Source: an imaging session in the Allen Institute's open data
# A mouse that scored zero still reacted to the changes, and its inhibitory cells carried both picture and movement

By the task's own score, this mouse did nothing. It was meant to lick for water whenever a flashing picture changed, and it missed all 350 scored changes. The running wheel tells a different story. A quarter of a second after many changes, the resting mouse jerked the wheel backward by about 3 mm. Early in the hour it did so for about seven changes in ten. By the end, having earned no water, it did so for two.

That small movement helps to separate what drives the inhibitory cells of primary visual cortex (V1). They carried three signals. One marked a new picture, was strongest in the deeper cells, and persisted as the mouse's reaction faded. One announced movement, even very slight movement, and reached nearly every cell. The third rose in the upper cells whenever the pictures paused, and it roughly doubled after the first quarter of an hour.

## The circuit and the experiment

Cortical inhibition comes from several families of cells, known from other work. Parvalbumin (PV) cells inhibit the bodies of excitatory neurons and follow local activity closely. Somatostatin (SST) cells inhibit dendrites. VIP cells, common in the upper layers, mainly inhibit SST cells and are recruited by arousal. Layer 1 holds further types, including neurogliaform cells.

In this five-month-old male, the calcium indicator jGCaMP8s was targeted to all of these families together, so any assignment of a cell to a family below is a guess. The recording holds 497 cells in a column 400 µm wide, at eight depths from 28 to 286 µm, spanning layer 1 and layer 2/3. Each was sampled about 11 times a second. Activity is given as the percentage rise in fluorescence over baseline (ΔF/F). Visual responses began about 50 ms after picture onset, as expected if the clocks agree.

For an hour, one of eight natural pictures flashed for 0.25 s every 0.75 s. The picture changed 355 times, and 190 flashes were left out. Five minutes of grey screen came before and after, and a film ended the session. In the standard protocol this stage uses a second picture set that the mouse met only recently, after training on another.

The sensor logged two licks in the whole session, neither in response to the free drops of water that came with the first five changes. The mouse may not have licked, or the spout or sensor may have failed. Either way, the rest of the hour went unrewarded.

## A fading reaction and a lasting signal

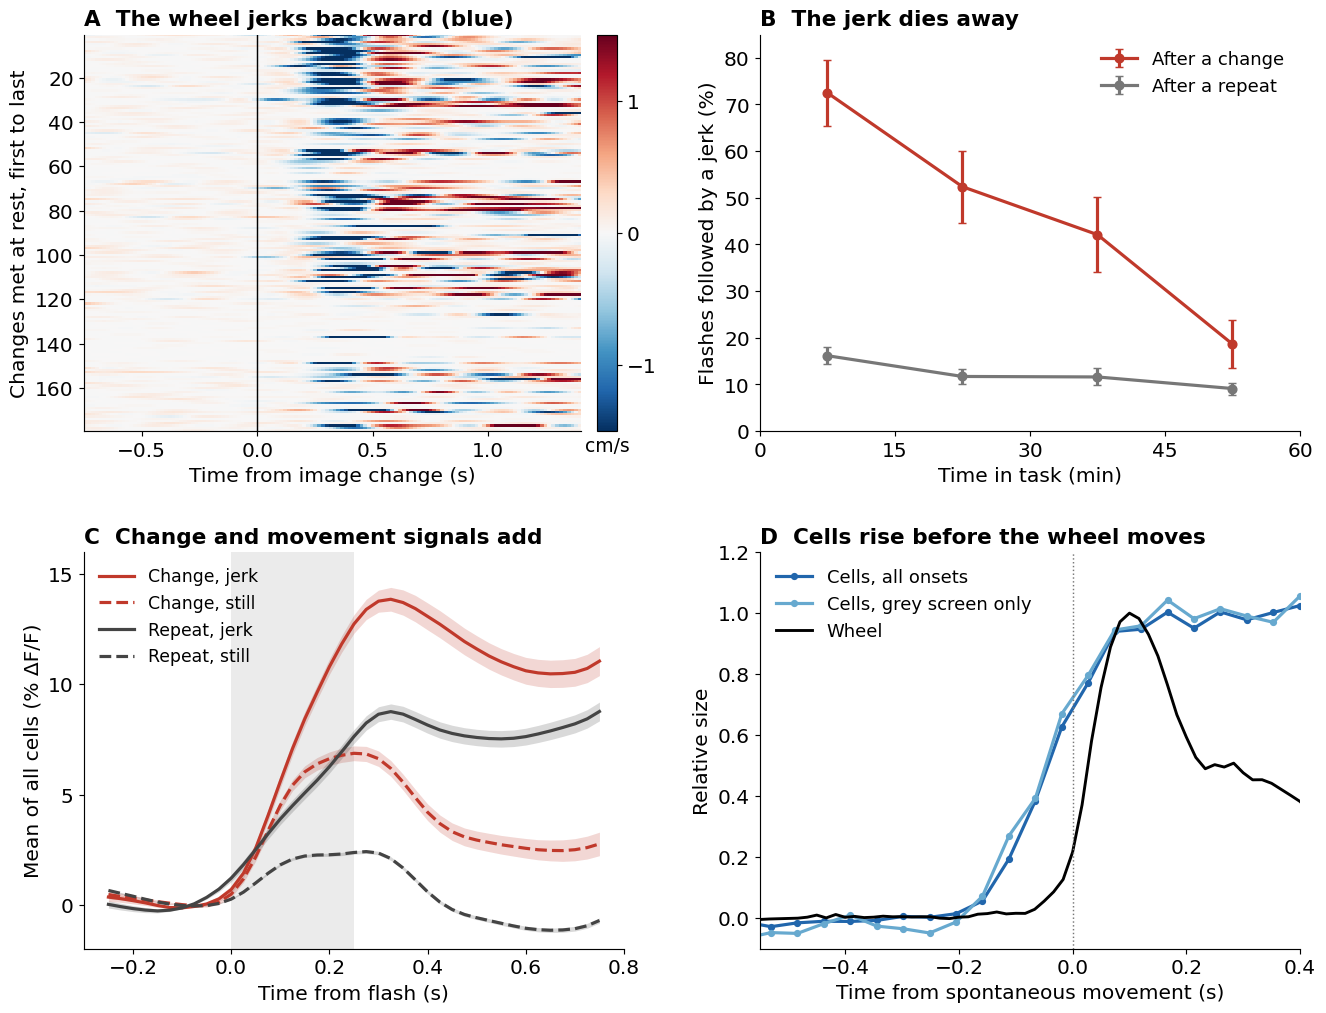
**1. The mouse reacted to changes with its body, less and less often.** The wheel was at rest before 179 changes. A backward jerk followed 78 of them (44%), against 12% of repeated pictures and 4 of 24 sham changes, in which the picture stayed the same. The jerk was stereotyped (panel A). It began a median 0.26 s after the change, and half of all jerks began between 0.22 and 0.31 s. Omitted flashes did not provoke it (7%), although the picture's return after the gap sometimes did (21%). The strongest trigger by far was a new picture.

Across the four quarters of the hour, the share of changes that drew a jerk fell from 73% to 52%, 42% and 19% (panel B). Jerks after repeats fell much less, from 16% to 9%.

Two explanations fit. The jerk may be the postural part of a trained reach for the spout, which faded because it never paid. Or it may be an orienting reflex that habituated. Head-fixed mice are known to fidget at visual stimuli, and to fidget less as the stimuli become familiar (Kaplan and colleagues, 2016, eLife). This session cannot choose between the two, but it does show that a logged miss was often a change the mouse had detected.

**2. The cells add a change signal to a movement signal.** With the wheel motionless, a repeated picture raised the average cell by 2.2% and a new picture by 6.4% (panel C). On those motionless trials about half of the cells responded reliably more to the change, and none reliably less. A repeat followed by a jerk gave 7.0%. If change and movement simply summed, a change followed by a jerk should give 11.2%. It gave 11.6%. On those trials, then, about two-fifths of what looks like a visual response belongs to the mouse's reaction. A similar independence of fidgets and visual responses has been reported across mouse visual areas (Ramadan and colleagues, 2022, eNeuro).

The change signal held up as the behaviour faded. Between the first and second half hours, jerks fell from 62% to 28% of changes. The extra response to a change over a repeat, on motionless trials, barely moved: 4.6% and then 4.2%, each uncertain by about half a point. Vision was not entirely constant, however. Even on motionless trials, the response to repeats shrank by over a third between the first quarter and the last, and the total response to changes shrank too.

The change signal was gone by the second flash of the new picture. Its likely source is adaptation: a repeated picture weakens its own inputs, while a new one arrives through rested ones. Because that contrast survived, one guess is that the jerk was lost further on, in circuits that turn the signal into action.

## Inhibitory cells follow the smallest movements

**3. The cells rise about a tenth of a second before the wheel moves.** The mouse also began 226 movements from rest with no change or omission nearby. At these moments 94% of cells became reliably more active, and the population rose by about 8%. The rise began roughly 125 ms before the wheel's and reached half height about 75 ms ahead of it (panel D above), a lead of about one imaging frame. Not all these movements were truly spontaneous: during the task, twice as many as expected by chance began 0.2–0.35 s after a flash. But the 51 made in front of a blank grey screen showed the same lead, so flashes do not explain it. Calcium signals lag spikes, which works against finding such a lead.

The warning was brief. Activity showed no build-up earlier in the preceding second. Nor did the population's level before a change foretell whether the mouse would jerk. After allowing for picture and time in the session, it scored 0.51 on a scale where 0.5 is chance and 1 is perfect. The first 0.2 s of the response did only a little better, at 0.60.

V1 therefore seems to be told of a movement as it is launched. Cholinergic and noradrenergic axons in cortex are known to become active even with brief facial twitches (Collins and colleagues, 2023, eLife). They are plausible messengers, as is feedback from motor areas. The face or eyes may move before the wheel does, so the lead is over the wheel and not necessarily over every muscle.

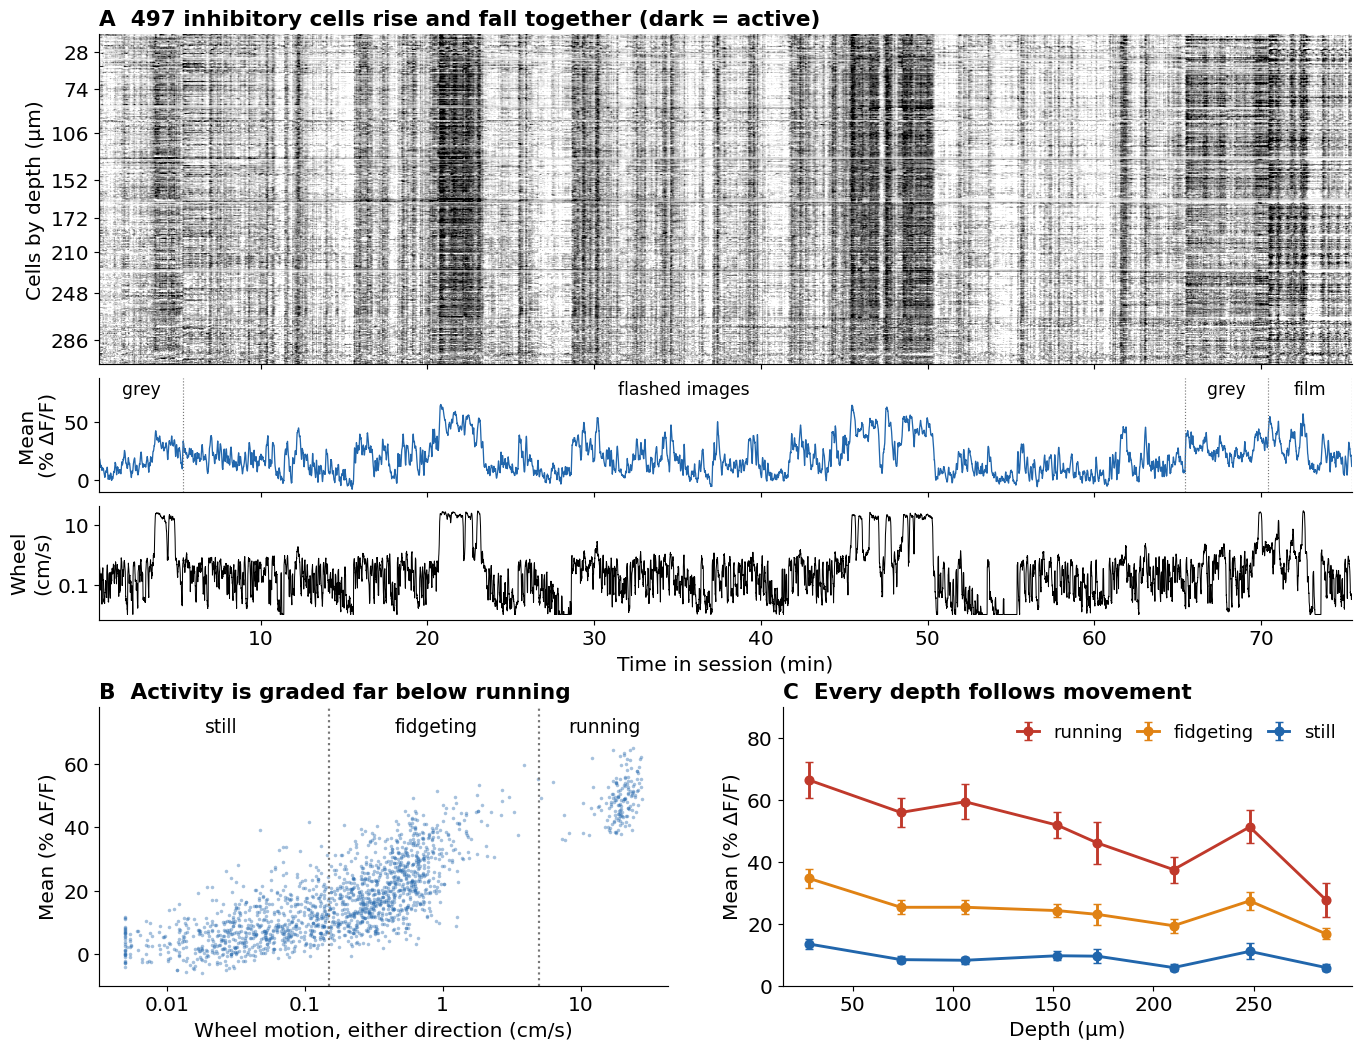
**4. A mouse that is not running passes through very different inhibitory states.** This mouse ran for only 8% of the task, at about 20 cm/s. It was still for 49%. For the other 43% it fidgeted, rocking the wheel at about 0.5 cm/s and going almost nowhere. Mean activity was 9% when still, 24% when fidgeting and 49% when running. Fidgeting thus brought nearly two-fifths of the effect of running with a fortieth of the motion (panel B). The step from stillness to fidgeting was about twice the average response to a picture change.

The cells moved largely as one body (panel A), at every depth (panel C). A single shared fluctuation accounted for 45% of their second-to-second variance. Wheel motion on a logarithmic scale, which gives weight to tiny movements, predicted 73% of the variance in mean activity in held-out stretches. Ordinary running speed predicted 39%, and wheel records shifted in time at most 7%. With all running removed, the small movements still predicted 56%.

During the task, 95% of cells rose reliably with movement and only two cells fell. Displacement of the brain should brighten some cells and dim others, so it is a poor explanation. So is stray light from surrounding fibres: cell bodies brightened more than twice as much as their surroundings, and 89% still rose reliably when the surrounding signal was subtracted in full.

The near unanimity is surprising, because some inhibitory subtypes at these same depths are known to be most active at rest in front of a grey screen (Bugeon and colleagues, 2022, Nature). The pictures may account for part of the difference. On the grey screen here, 12% of cells tended to fall with movement, mostly deeper ones, and 13 cells did so reliably. In equally long stretches of the task, only 1–4% tended to fall. The probable cause of the shared signal is arousal, with the wheel as a sensitive gauge of it. Without a pupil measurement, arousal and movement cannot be separated.

## What the upper cells do when the pictures pause

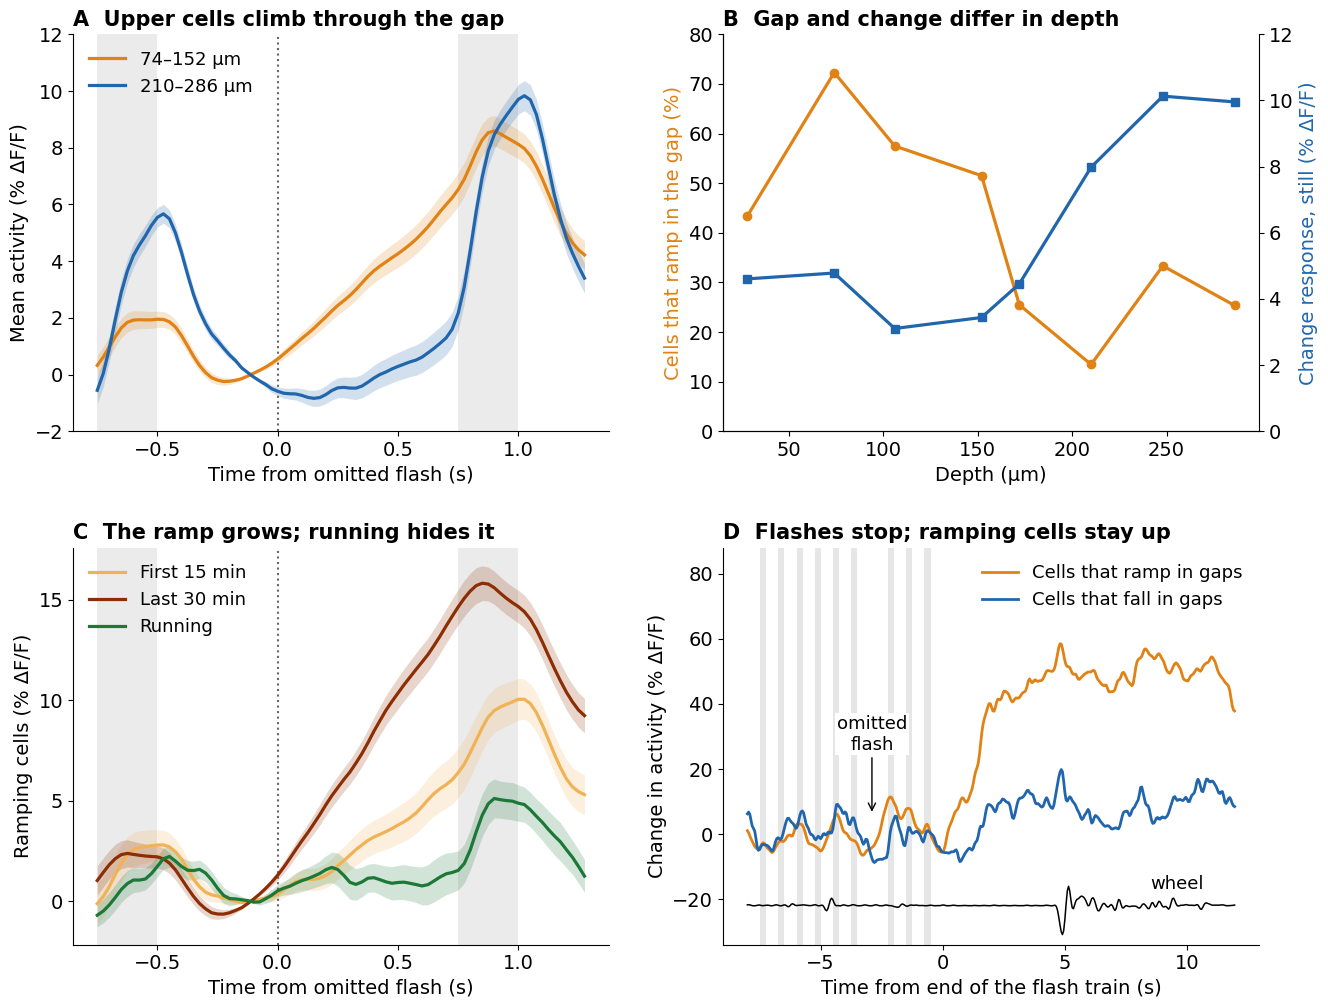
**5. Upper cells climb through gaps, while deeper cells answer pictures.** When a flash was left out, 200 cells (40%) ramped up through the gap and 72 (14%) fell. Ramping cells made up 59% of those at 74–152 µm but 24% of those at 210–286 µm (panels A and B). The response to a change ran the other way, at 3.9% in the upper group and 9.9% in the deeper group on motionless trials. The balance tipped between about 150 and 210 µm. The shallowest cells, at 28 µm, were intermediate, with about 45% ramping. These are overlapping tendencies, since half of the ramping cells also responded reliably more to changes than to repeats on motionless trials.

The ramp does not look like surprise. It started 0.1–0.2 s before the missing flash was due, when the mouse could not yet know it was missing. It did not need movement either, reaching 9% in ramping cells over 71 gaps with a motionless wheel. Electrical recordings in this task likewise show firing that ramps straight through the time of the omitted picture (Nitzan and Buzsáki, 2025, Science Advances).

The end of the task supplied one very long gap (panel D). The ramping cells rose by 40 points within two seconds, although the wheel did not move for almost five. Through the five minutes of grey they averaged 22 points above their level in the last five minutes of flashes, at matched movement. Cells with bigger ramps made bigger steps (rank correlation 0.57). Their fluorescence in stillness returned to its level on the grey screen before the task, though the other cells had dimmed in between, so the exact match may be chance. This happened only once, and its steepest part may include a burst of arousal.

The simplest reading is that the stream of pictures holds these cells below their grey-screen level, and each pause lets them start to recover. VIP cells are the best candidates, since they are known to be suppressed by familiar pictures and to ramp during omissions (Garrett and colleagues, 2020, eLife). The deeper, picture-driven cells are probably richer in PV and SST types, and could supply the suppression.

Running nearly erased the ramp, to 1% against 10% otherwise (panel C). The cells were then already at about 60%, so they, or the indicator, may have had little room to rise. Only 22 gaps, from two spells of running, support this comparison.

**6. The ramp grew within the hour.** Outside running, the ramp measured 5%, 10%, 13% and 12% in successive quarters. It grew in 85% of the ramping cells. Meanwhile the same cells' response to a repeated picture roughly halved. Their activity shifted away from the pictures and into the pauses.

A general change in sensitivity cannot easily move two responses in opposite directions, and these cells' response at the start of a movement stayed at 9–10% throughout. The growth also appeared in motionless gaps alone. Some of it may still be drift. The focal planes moved by 3–8 µm, and cells that brightened over the hour gained twice as much ramp as cells that dimmed, though both groups gained. Ramps were also larger when they started from a lower level. Allowing for starting level, movement and picture leaves a gain of 4–6 points after the first quarter. An early rise is therefore better supported than steady growth all hour.

Garrett and colleagues found that VIP cells are driven by novel pictures but ramp between familiar ones, comparing separate sessions. A shift in that direction took place here within about half an hour, without earned rewards. One guess is that exposure alone strengthens the inhibition that each picture sends to these cells. But the mouse was also giving up its reaction over the same period, and familiarity cannot be told apart from waning engagement.

## What a listener could learn from these cells

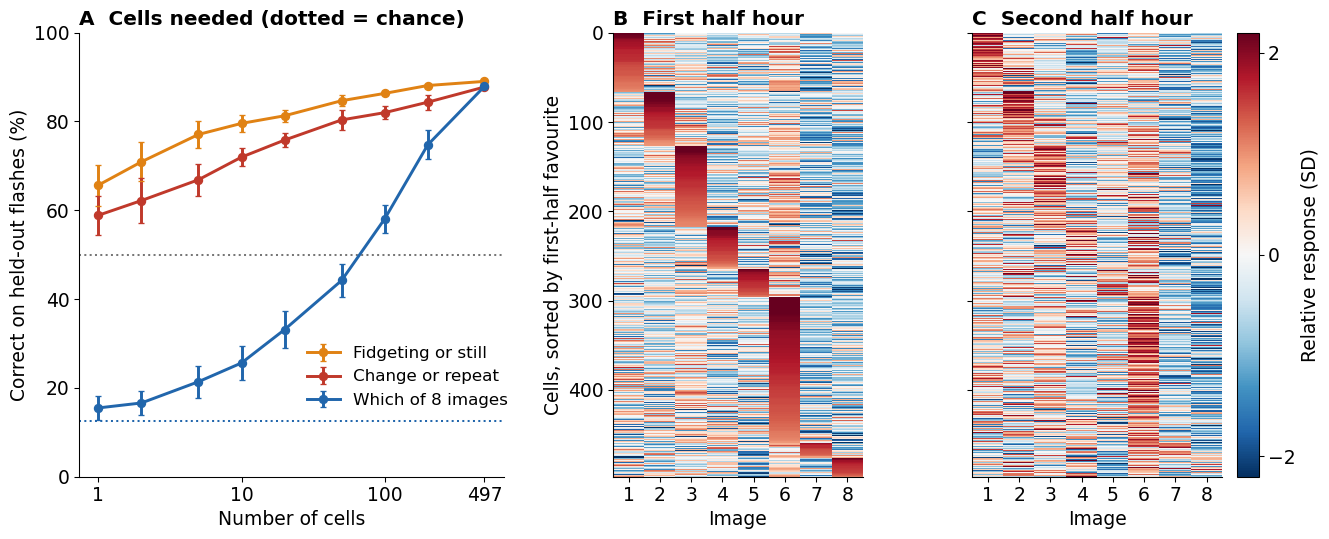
**7. Almost any few cells report the mouse's state, but naming the picture takes many cells, or well-chosen ones.** On held-out data, ten randomly chosen cells told fidgeting from stillness 80% of the time, and all 497 reached 89% (panel A). Ten cells told a change from a repeat 72% of the time, 50 cells 80%, and all cells 88%. That readout borrows from movement: it caught 96% of changes followed by a jerk but 70% of motionless ones.

Naming which of the eight pictures had just appeared was much harder. From the response to its first flash, ten random cells scored 26%, 100 cells 58% and all cells 88%, against chance of 12.5%. The information was unevenly spread, however. The ten most informative cells, picked on separate trials, scored 57%, and the best 50 scored 85%. The whole population still scored 84% on changes that drew no movement, so the cells carried the picture's identity even when the wheel showed no reaction.

A random cell says little, probably because most are broadly tuned. The typical cell responded to seven of the eight pictures on their first flash. Its best response was only 1.7 times its average, or 2.2 times on motionless trials. Over all flashes, repeats included, three-quarters of cells distinguished the pictures reliably, and one picture was the favourite of 38%.

These preferences were fairly stable (panels B and C). A cell's profile across pictures correlated at a median 0.73 between the two half hours. Interleaved trials, which show the limit set by noise, gave 0.80, and unrelated cells gave 0.21. The exact favourite held in 44% of cells, against 53% for interleaved trials and 19% by chance. Most apparent switching was therefore noise among near ties, with a little real drift.

Neighbours were also slightly alike. Profiles of cells in different planes correlated at 0.27 when they lay within 50 µm sideways, and at 0.13 beyond 300 µm. Some of this may be stray light, since the surrounding fibres showed the same pattern far more strongly, and subtracting their signal in full left 0.14 and 0.05. Broad tuning with a weak local likeness is what would be expected if each inhibitory cell pools many nearby excitatory cells that view the same part of the picture.

## What this session adds

In this one mouse, the level of inhibitory activity in upper V1 mainly followed the animal's own state, down to movements that would usually be counted as rest. Visual signals were added on top, with pictures favouring the deeper cells and pauses the upper ones. Over an unrewarded hour the body's reaction to a change became about a quarter as frequent and the response to pauses grew, while the cells went on marking changes and distinguishing pictures. Excitatory cells were not recorded. Because some of these interneurons inhibit others, whether their joint rise quiets the cortex or releases it remains open.

